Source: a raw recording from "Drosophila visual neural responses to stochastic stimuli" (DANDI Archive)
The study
The authors alter ion channel expression in single neuron types of the fly's motion-detection circuit and ask how the timing of excitatory and inhibitory inputs relates to the speed tuning of motion detection. Direction-selective T4 cells (light edges) receive excitation from Mi1 and Tm3 and inhibition from Mi4 and CT1.

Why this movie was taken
It is one of many recordings of identified neuron types, made from control and manipulated flies during visual stimulation; it was not chosen for its content and may be uneventful. A living female Drosophila expresses the bacterial sodium channel NaChBac in Mi1. Mi1 axons in the optic lobe are imaged by two-photon microscopy (930 nm) with GCaMP6f, brighter when calcium rises. One grey fluorescence panel. The clip is an excerpt (raw frames 10137-10916 of 11577), 0 to 59.69 s, 195 frames, each averaging 4 raw frames, about 0.31 s apart. Times assume 13 Hz; a series header says 3 Hz, taken as an error. The stimulus shown and its times are not stored. The scale is not recorded, and orientation may be rotated or mirrored. Contrast is fixed, with 1 px smoothing; bleaching is uncorrected. Frames appear already motion-corrected, so black margins or jumps can occur; stripes or uniform flicker are probably stray stimulus light.

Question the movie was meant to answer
Does calcium signal in the NaChBac-expressing Mi1 axons change during the visual session, and if so where, when and with what time course?

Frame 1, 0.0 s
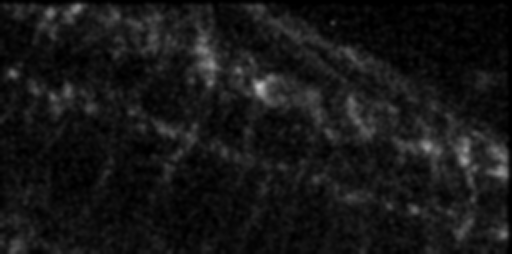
Mi1 neurons carry brightness-increase signals through the fly's medulla, with one Mi1 cell serving each visual column. From other work, light lowers glutamate release from the lamina cell L1 and so relieves Mi1 of inhibition, although GABAergic inputs also shape the ON response (PMC6845231). Mi1 then depolarises, largely in a graded way, calcium enters its terminals, and acetylcholine release onto T4 dendrites in layer M10 supplies part of the excitation that T4 compares with delayed inhibition from Mi4 and CT1.

Here Mi1 also carries NaChBac, a voltage-gated sodium channel that inactivates slowly. It could amplify or prolong depolarisation, or make it regenerative, but in Kenyon cells it lowered excitability and odour-evoked calcium (PMC12487611), so its effect in Mi1 cannot be assumed. GCaMP6f will report the resulting calcium, though its own kinetics and the 0.31 s sampling blur fast events.

At this moment the Mi1 processes show moderate, uneven fluorescence. Swellings lie along two roughly parallel bands, joined in places by thin neurites running across them, as expected of columnar cells that arborise in separate layers. The bands are probably medulla strata, but I cannot assign them to M1, M5 or M9/10. Brighter swellings may reflect more indicator, more membrane in focus or calcium that is already raised, so this frame cannot serve as rest.

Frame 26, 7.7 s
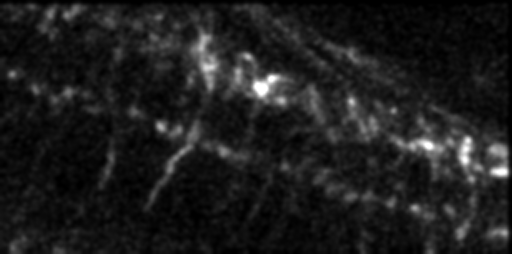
Calcium has just risen steeply in central and right-hand Mi1 cells. They were not at rest when the clip opened: right-hand terminals roughly doubled to a brief peak at 0.6 s, then declined to a low by about 3.5 s and stayed there to 6.5 s, the better baseline. Central terminals and the thick crossing neurite led the new rise, jumping at 7.1 s, and the right-hand terminals were highest at 7.7 s. The second band brightened more modestly, and the crossing neurite lit along its length, so calcium rose in connecting processes as well as terminals.

The left-hand columns barely changed, although several of their swellings and neurites had brightened at about 1.2 s. This patchiness argues against stray light or a whole-field focus shift as the cause.

The tissue-free background, faintly lit and steady through the lull, becomes less steady around the rise, as it was in the first seconds. It is probably stimulus light, so a visual epoch probably began here and depolarised Mi1 enough to open voltage-gated calcium channels. NaChBac may add to this, but without a control its share is unknown.

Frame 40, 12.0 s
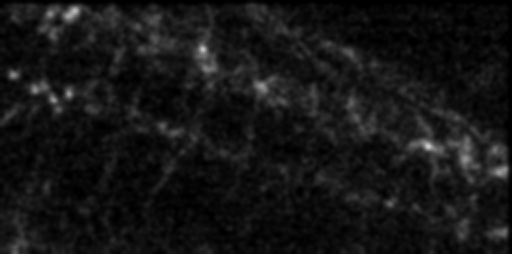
The Mi1 cells have ended a calcium rise that lasted almost 5 s. Central terminals and the crossing neurite fell by about half between 7.7 and 9 s, whereas right-hand terminals stayed well raised throughout. All of them then climbed again at 10.8 s, the crossing neurite to nearly three-quarters of its first peak, and the right-hand terminals reached their highest level of this rise at 10.8–11.4 s. They fell steeply between 11.7 and 12.0 s. Displaced, blurred tissue at 10.5 s deepened the dip before the rebound, but the later frames are well aligned and keep the increase.

So long a rise outlasts GCaMP6f's response to a brief event, so calcium entry continued, through prolonged visual drive, slowly inactivating NaChBac current or both. The tissue-free background flickered strongly from about 9.5 to 11.7 s and then steadied as calcium fell, which suggests that a fluctuating stimulus ended.

Left-hand second-band terminals brightened modestly at 11.7 s and were fading at 12.0 s. They therefore responded near the end of the epoch, perhaps because their receptive fields saw a different part of the stimulus.

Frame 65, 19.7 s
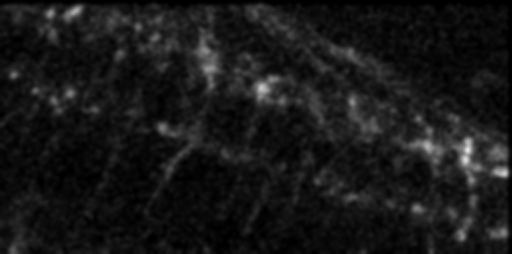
Mi1 cells on both sides of the field have gone through a new calcium rise, with closely spaced onsets but different durations. Most arbors were low from about 12.5 to 16.6 s. In that lull one brighter-band terminal left of centre lit alone at 12.6–13.8 s, reaching about three times its resting level, and was dim again by 14.2 s. This was probably local activity of a single cell.

At 16.9 s, within one frame, central and left-hand terminals and several crossing neurites rose together; right-hand terminals climbed over the next 1.5 s. Left-hand terminals fell back by 17.8 s and flared again briefly at 18.8 s. The main central swelling stayed high until 18.8 s and was falling by 19.7 s, while a right-hand process remained bright along its length. Tissue at 16.0 s is poorly aligned, but the jump lies between two well-aligned frames, so focus cannot explain it.

The tissue-free background, steady through the lull, began to flicker strongly by 17.5 s. A fluctuating visual stimulus therefore probably drives the rise, with receptive-field position, and perhaps NaChBac level, setting each cell's course.

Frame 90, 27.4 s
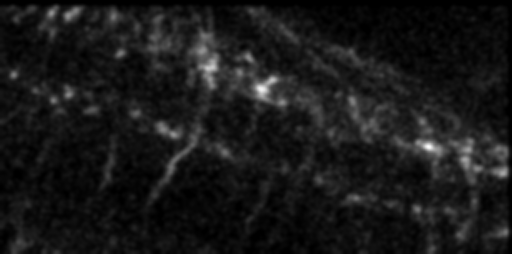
The Mi1 cells ended one long calcium rise and began another, with left-hand columns active alone in between. Right-hand terminals dipped at 20.9 s, rose again at 21.2–21.8 s, and dropped by nearly half within one frame at 22.2 s. Their calcium had been raised for about 5 s. The background flicker stopped at the same time, so a stimulus epoch probably ended.

At 24.9 s, in this steady-background interval, left-hand second-band terminals, left-hand brighter-band terminals and an adjoining neurite were bright while central and right-hand terminals stayed low. They were dim again by 25.8 s. After a small increase at 26.5 s, the main central swelling, the crossing neurite and right-hand terminals jumped together at 27.1 s and were still raised at 27.4 s. The left-hand event therefore ended about 1 s before the central rise and was not a handover. Tissue at 23.4 s is poorly aligned, but 24.9 and 27.1 s are not, so focus cannot easily explain these regional changes.

Central rises have now begun near 7, 17 and 27 s. This roughly 10 s recurrence suggests a repeating stimulus or a slow intrinsic rhythm; three events cannot establish it.

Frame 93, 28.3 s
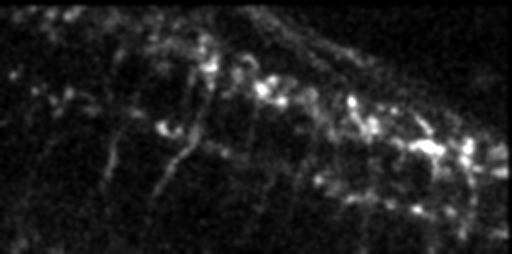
The right-hand and central Mi1 cells are still accumulating calcium, while the left-hand columns stay near rest. From 27.4 to 28.3 s right-hand terminals brightened through successive frames in both bands, nearly doubling in the brighter band, and short processes leading into that band lit up too. This joint rise suggests that depolarisation reaches the whole arbor of each cell, as expected of a small, largely graded neuron.

A climb lasting about 0.9 s outlasts GCaMP6f's own rise, so calcium entry probably continued. Persistent NaChBac current could sustain it, but so could prolonged or successive visual drive. The largest right-hand terminals now saturate the display, hiding their peak.

Central terminals rose too, by a smaller fraction, and the thick crossing neurite dipped at 27.7 s before recovering by 28.3 s. Both regions had jumped together at 27.1 s, so the columns differ in amplitude more than in onset, and there is no clear sweep from left to right. Fine neurites coming and going suggest slight focus drift, which cannot readily explain the strong regional rise.

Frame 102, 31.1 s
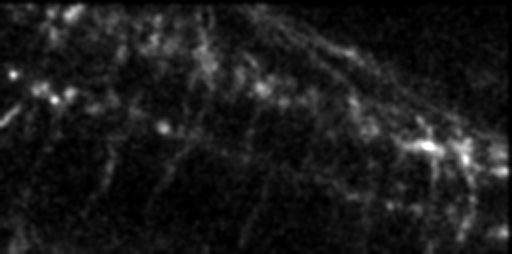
The Mi1 population is splitting: central columns are clearing calcium, right-hand columns hold theirs, and left-hand columns have just switched on. The main central swelling and thick crossing neurite faded unevenly and are now well below 28.3 s. Right-hand brighter-band terminals fell and recovered repeatedly, with lows near 28.9 and 30.2 s and their highest level of this rise at 30.5 s. Their calcium has been raised for about 4 s. Prolonged drive or slowly inactivating NaChBac current could sustain it. Their second-band neighbours dimmed more, so layers may clear calcium at different rates despite rising together.

Tissue at 28.9 s is displaced, which deepens that dip, but the rebound at 30.5 s falls in well-aligned frames and coincides with renewed background flicker. It was probably a further bout of drive rather than a return to focus.

Between 30.8 and 31.1 s several left-hand second-band terminals, brighter-band terminals above them and a nearby neurite brightened abruptly as central ones fell. Left-hand cells also lit near the end of the earlier rises, at 11.7 s and faintly at 22.5 s. They may therefore follow the same roughly 10 s cycle at a later phase, besides lighting at other times.

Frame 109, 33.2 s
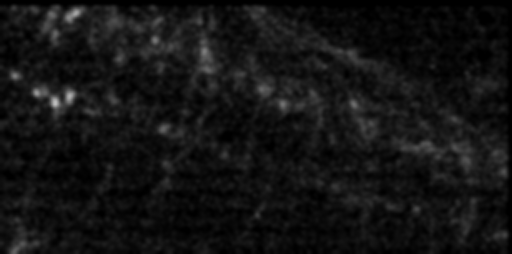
The right-hand Mi1 cells have ended their long calcium elevation. After a dip at 31.4 s their terminals, processes and a neighbouring column toward the centre surged at 31.7 s. They were still raised at 32.0 s, had fallen steeply by 32.6 s in both bands, and were low by 32.9 s. Calcium had stayed up for about 5 s yet mostly cleared in about 1 s. Calcium removal here is therefore quick, and the long elevation points to sustained entry that then stopped. The background flicker ended at about the same time, so the visual drive probably ended; NaChBac inactivation could also have helped the membrane repolarise.

Left-hand second-band terminals peaked at 31.4 s, dimmed during the right-hand surge, then were bright again at 32.6–32.9 s as the right went quiet. Their edge neurite faded and returned too, so focus may contribute to that dip. At 33.2 s some general dimming is probably motion or focus, but the left terminals remained above their floor, so columns still differ.

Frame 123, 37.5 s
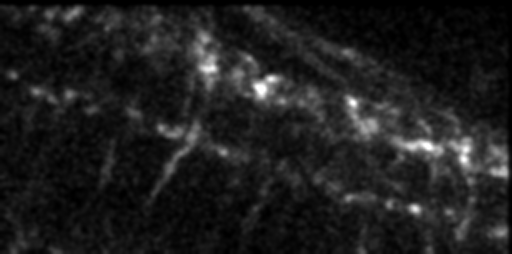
The Mi1 cells have rested for over 3 s and then entered another broad calcium rise. Central and right-hand arbors stayed low from 32.9 to 36.6 s while the background light was steady. Left-hand second-band terminals faded by 33.8 s, then brightened alone at 36.0–36.6 s. At 36.9 s central terminals, the thick crossing neurite and far-right terminals all began to rise, and by 37.5 s central and right-hand terminals had surged in both bands while the left group dimmed. Sharper focus may exaggerate the neurites, but not these opposite changes.

No column clearly led within the 0.31 s sampling, so this onset does not look like a sweep across columns. Central rises starting near 7, 17, 27 and 37 s make a recurrence of about 10 s more convincing. The background light also becomes unsteady again as each rise gets under way. A repeating stimulus epoch would explain both, with receptive-field position shaping each column's course. An intrinsic cycle remains possible in principle, since the quiet period could let NaChBac recover from inactivation.

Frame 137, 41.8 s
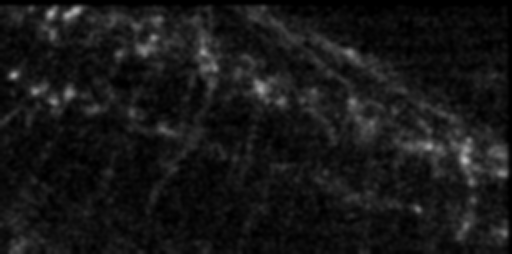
The Mi1 cells are leaving their broad calcium rise at different rates, and the left-hand columns have lit again. Right-hand terminals in both bands fell to about half by 38.2 s and then fluctuated. They parted only late: at 41.2 s the brighter band was still near four-fifths of its peak, while the second band was under one-third. This suggests layer differences in calcium entry or clearance, although I cannot trace every pair to one cell. The thick crossing neurite faded gradually. The main central swelling stayed raised to 41.5 s with a dip near 40.3 s, then fell with the right-hand terminals by 41.8 s, as the rise ended after about 5 s. Prolonged drive or persistent NaChBac current could explain the plateau.

The brighter-band terminal left of centre that lit alone at 12.6–13.8 s fired again. It rose slightly at 39.4 s, was intensely bright from 40.0 to 41.5 s and was back near rest by 42.2 s. Its neighbours barely changed, so this is probably a recurring local or single-cell event, perhaps regenerative. It came once in a lull and once during a rise, so it does not simply follow the shared drive.

Left-hand second-band terminals rose at 41.2–41.5 s, before the right fell, as they had near the end of earlier rises.

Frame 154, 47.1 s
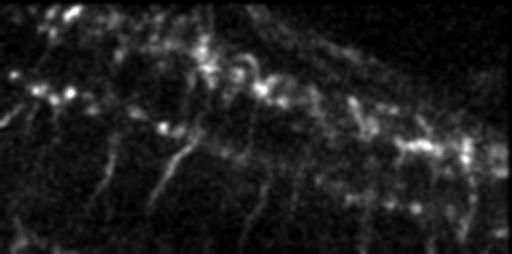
The Mi1 cells have gone through another quiet period and begun a fifth broad calcium rise. Central and right-hand arbors finished clearing calcium by 42.5 s and stayed low through 46.2 s. During this lull, left-hand second-band terminals and their edge neurite lit alone at 44.9–45.5 s, then dimmed by 46.2 s. By 47.1 s, within about 0.9 s, central and right-hand terminals had surged together and several crossing neurites lit along their length. The fibres beyond the brighter band brightened far less, and the tissue-free background did not rise, which argues against a field-wide light change, though tissue displaced at 43.7 s and sharper now may exaggerate thin neurites.

Central rises now begin near 7, 17, 27, 37 and 47 s. Such regular timing across separate cells favours a repeating visual stimulus over independent NaChBac-driven cycles, which would probably drift apart; NaChBac could still steepen each onset. The left terminals re-brightened with the central ones this time, as near 17.2 s, so left-central alternation is not strict.

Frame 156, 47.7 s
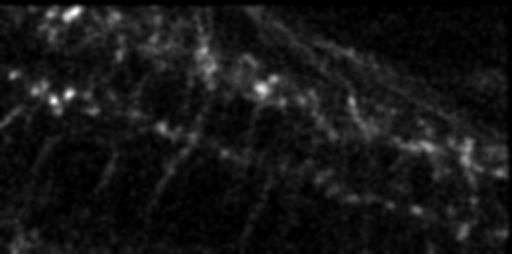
The Mi1 cells lost calcium almost as soon as their fifth broad rise began. Right-hand terminals in both bands faded stepwise from 47.1 to 47.7 s, to less than a quarter of their rise, and the thick crossing neurite lost most of its increase. The main central swelling kept about half of its rise. Left-hand terminals went on rising to 47.4 s and had only begun to fall by 47.7 s, so the dimming is regional and not a uniform light change.

A fall within 0.6 s is fast enough for GCaMP6f if calcium entry slowed sharply, as at 32–33 s. The tissue stays aligned with its neighbouring frames, so a gross movement is not the cause, although the right-hand processes changed outline a little and a slight focus shift may add to the drop. Earlier broad rises often lasted several seconds and had similar brief dips, so I cannot yet call this the end of the response. A dip this early shows that NaChBac does not impose a fixed plateau; moment-to-moment visual drive probably sets the level.

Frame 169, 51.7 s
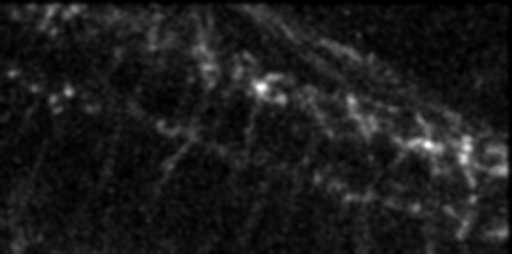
The right-hand Mi1 cells have resumed calcium accumulation, so the fall at 47.7 s was a dip within the fifth broad rise, not its end. Both bands rebounded within one frame at 48.0 s to about half of their 47.1 s level. The brighter band then fluctuated and climbed from 50.2 s to a peak near 50.8–51.1 s, with attached processes becoming visible. It fell at 51.4 s and had only begun to recover by 51.7 s. The main central swelling rose by 48.0 s, wavered, and was bright from 49.8 to 51.1 s.

Calcium held up for several seconds with such ups and downs suggests repeated or varying depolarisation, as from a fluctuating stimulus, with slowly inactivating NaChBac current perhaps helping to hold it up. The background light flickered through this interval, and it was dim at 51.1–51.4 s, close to the fall.

Right-hand second-band terminals recovered about as completely as brighter-band ones at first and lagged only modestly later, so the layer difference at 40–41 s is not a fixed property. Left-hand second-band terminals fell by 48.3 s and have stayed fairly low, with a weak flicker at 50.5–50.8 s.

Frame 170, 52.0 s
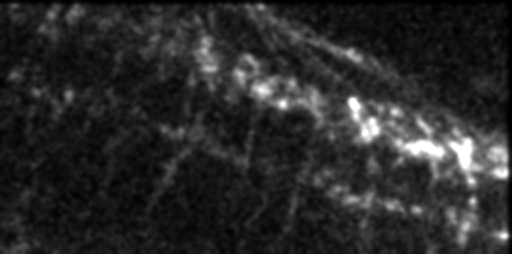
The right-hand Mi1 cells have taken in a second, much steeper load of calcium. Within about 0.3 s their brighter-band terminals went from moderate to display-saturating across several neighbouring columns, including those toward the centre. Right-hand second-band terminals and the main central swelling also rose clearly, while left-hand second-band terminals did not change beyond the background.

The tissue-free background brightened with this surge, from unusually dim at 51.1–51.4 s to its highest level so far. The visual field has therefore probably just become brighter, which is the change Mi1 is built to report. The added stray light is only a small fraction of the right-hand increase, so most of it is calcium. Several columns surging together fits shared drive, with NaChBac possibly steepening each cell's response.

The surge exceeds anything earlier in the clip and comes about 5 s after the fifth rise began, when earlier rises had ended. It is therefore probably a response to a new luminance step rather than a late phase of the repeating epoch. A slight focus shift may contribute, but is unlikely to explain an increase this large and regional.

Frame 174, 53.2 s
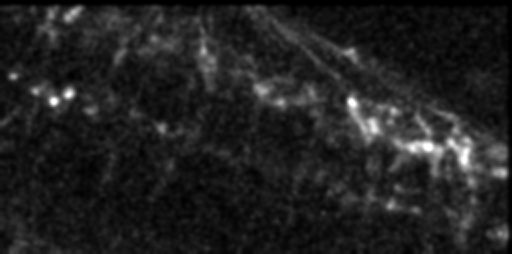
The right-hand Mi1 cells have passed their calcium peak and are clearing it quickly, while left-hand columns switch on. Brighter-band terminals rose further at 52.3 s, stayed display-saturated at 52.6 s, then fell clearly by 52.9 s and steeply by 53.2 s. Central terminals dimmed too. The background light stayed high and steady throughout, so if it reflects the stimulus, the calcium fell while the field was still bright. Other work finds Mi1's response to a brightness step transient (PMC12672718), so adaptation upstream or in Mi1 could explain this. NaChBac inactivation could also contribute.

Right-hand second-band terminals peaked at 52.3 s with the brighter band and fell sooner, so strong activation reaches both layers but ends earlier in one.

Left-hand second-band terminals did not rise above the added background until 52.9 s and were brightest at 53.2 s, when the right was already falling. Their delay may reflect a different receptive-field history or antagonism between columns. A focus shift may alter amplitudes, but hardly these opposite changes.

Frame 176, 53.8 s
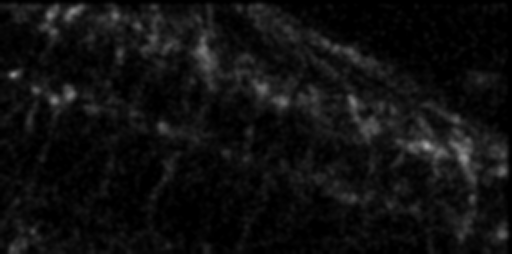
The right-hand Mi1 cells are still clearing calcium, and the left-hand activation has already faded. After allowing for background light, right-hand brighter-band terminals fell by nearly half from 53.2 to 53.5 s and again by 53.8 s, and their short processes and second-band partners nearly vanished. Calcium has therefore mostly cleared within about 1.2 s of the 52.6 s plateau, as expected if entry stopped and GCaMP6f's decay now sets much of the pace.

The background stayed bright until 53.5 s and dropped abruptly by 53.8 s to below any earlier sustained level. The stimulus light therefore probably went off or dark only after most of the calcium had gone, so the fall began through adaptation of the drive or NaChBac inactivation, not through lights-off. The lost stray light accounts for a large part of the last dimming step.

Left-hand second-band terminals peaked at 53.2 s and had returned near rest by 53.8 s, although the outermost one stayed fairly bright. Central terminals were already close to rest and changed little once background light is allowed for.

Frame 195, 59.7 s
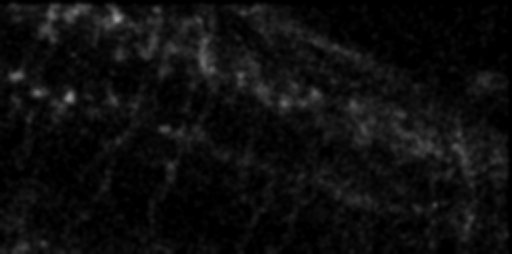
The Mi1 cells have settled into a quiet state, and the sixth broad rise expected near 57 s did not appear. Right-hand brighter-band terminals reached their floor by 54.2 s and stayed there. Central and left-hand terminals kept modest, fairly steady fluorescence, with only a faint fluctuation near 57.5–57.8 s, and no group showed a clear activation.

The background light has also stayed low and unusually steady since 53.8 s, so the stimulus had probably gone off, and the Mi1 rhythm stopped with it. An intrinsic NaChBac cycle should probably have continued. NaChBac alone evidently does not keep these cells active here, though without a control its effect on response size or duration remains unknown.

Much of the extra darkness of this stretch is lost stray light. Once that is allowed for, most terminals are near their level in the lulls between rises, so the cells had already been close to rest there and bleaching is slight. The far-right terminals sit about a quarter to a third lower, from weaker tonic drive in the dark or slight focus drift; the tissue is displaced at 59.7 s.

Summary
Mi1 neurons, one per visual column, depolarise to light increments; calcium then enters their terminals and drives acetylcholine release onto T4. Here they also carry NaChBac, which could prolong depolarisation, though in Kenyon cells it lowered excitability (PMC12487611). After an active start and a low by about 3.5 s, central and right-hand Mi1 arbors went through five broad calcium rises, beginning near 7.1, 16.9, 27.1, 37.2 and 47.1 s. The first four each lasted about 5 s with dips, involved both labelled bands and some connecting neurites, and ended within about 1 s. The tissue-free background, probably stimulus light, flickered during the rises and was steady between them. Near the fifth rise's expected end it stepped up (52.0–53.5 s), and the right-hand arbors gave their largest surge, which decayed while the light stayed high. It then went dark, and no sixth rise appeared. Left-hand columns lit briefly near the ends of rises (11.7, 31.4, 41.5 s), at two onsets (17.2, 47.4 s) and alone in lulls (24.9, 36.3, 45.2 s). A repeating visual stimulus that stopped explains most of this, with receptive-field position probably shaping each column's timing.

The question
Partly answered. Calcium signal clearly changes, in both bands and some connecting neurites. The frames at 27.4 and 37.5 s show broad rises, 52.0 s the surge with the background step, and 59.7 s the quiet end; 0.0 s is not rest. Rises recur about every 10 s, begin within roughly 1 s, last about 5 s and fall in about 1 s. A similar recurrence of 9.5–10.2 s appears in a control fly, more weakly, and strongly in a slowpoke fly, so NaChBac is not needed for the rhythm. Opposite changes in left and right columns rule out stray light or focus as the whole cause, although both alter amplitudes. Without logged stimulus times or matched controls, the movie cannot show what NaChBac contributes, and GCaMP6f with 0.31 s sampling hides faster dynamics.

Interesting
1. One brighter-band terminal left of centre lit twice while its neighbours barely changed: at 12.6–13.8 s in a lull and more strongly at 40.0–41.5 s during a rise. This could be a NaChBac-supported regenerative event in one cell. Low confidence in the cause, moderate in the event. Fast voltage imaging with sparse labelling, in NaChBac and control flies, would test it.

2. Late in two rises (31.1 and 41.2 s) right-hand second-band terminals had fallen much further than brighter-band ones, yet both rose together at onsets and at 52.3 s. Calcium entry or clearance may differ between layers, so output could too. Low to moderate confidence, because pairs were not traced to single cells. Volumetric imaging of single Mi1 cells, with an acetylcholine sensor in each layer, could resolve this.

3. The largest surge came with a step in background light and decayed from 52.6 s while the background stayed bright to 53.5 s. Mi1's own transient ON response (PMC12672718) may explain this, with or without NaChBac inactivation. Moderate confidence in the pattern, low in NaChBac's role. Repeat with logged luminance steps, receptive-field mapping and a non-conducting NaChBac control.

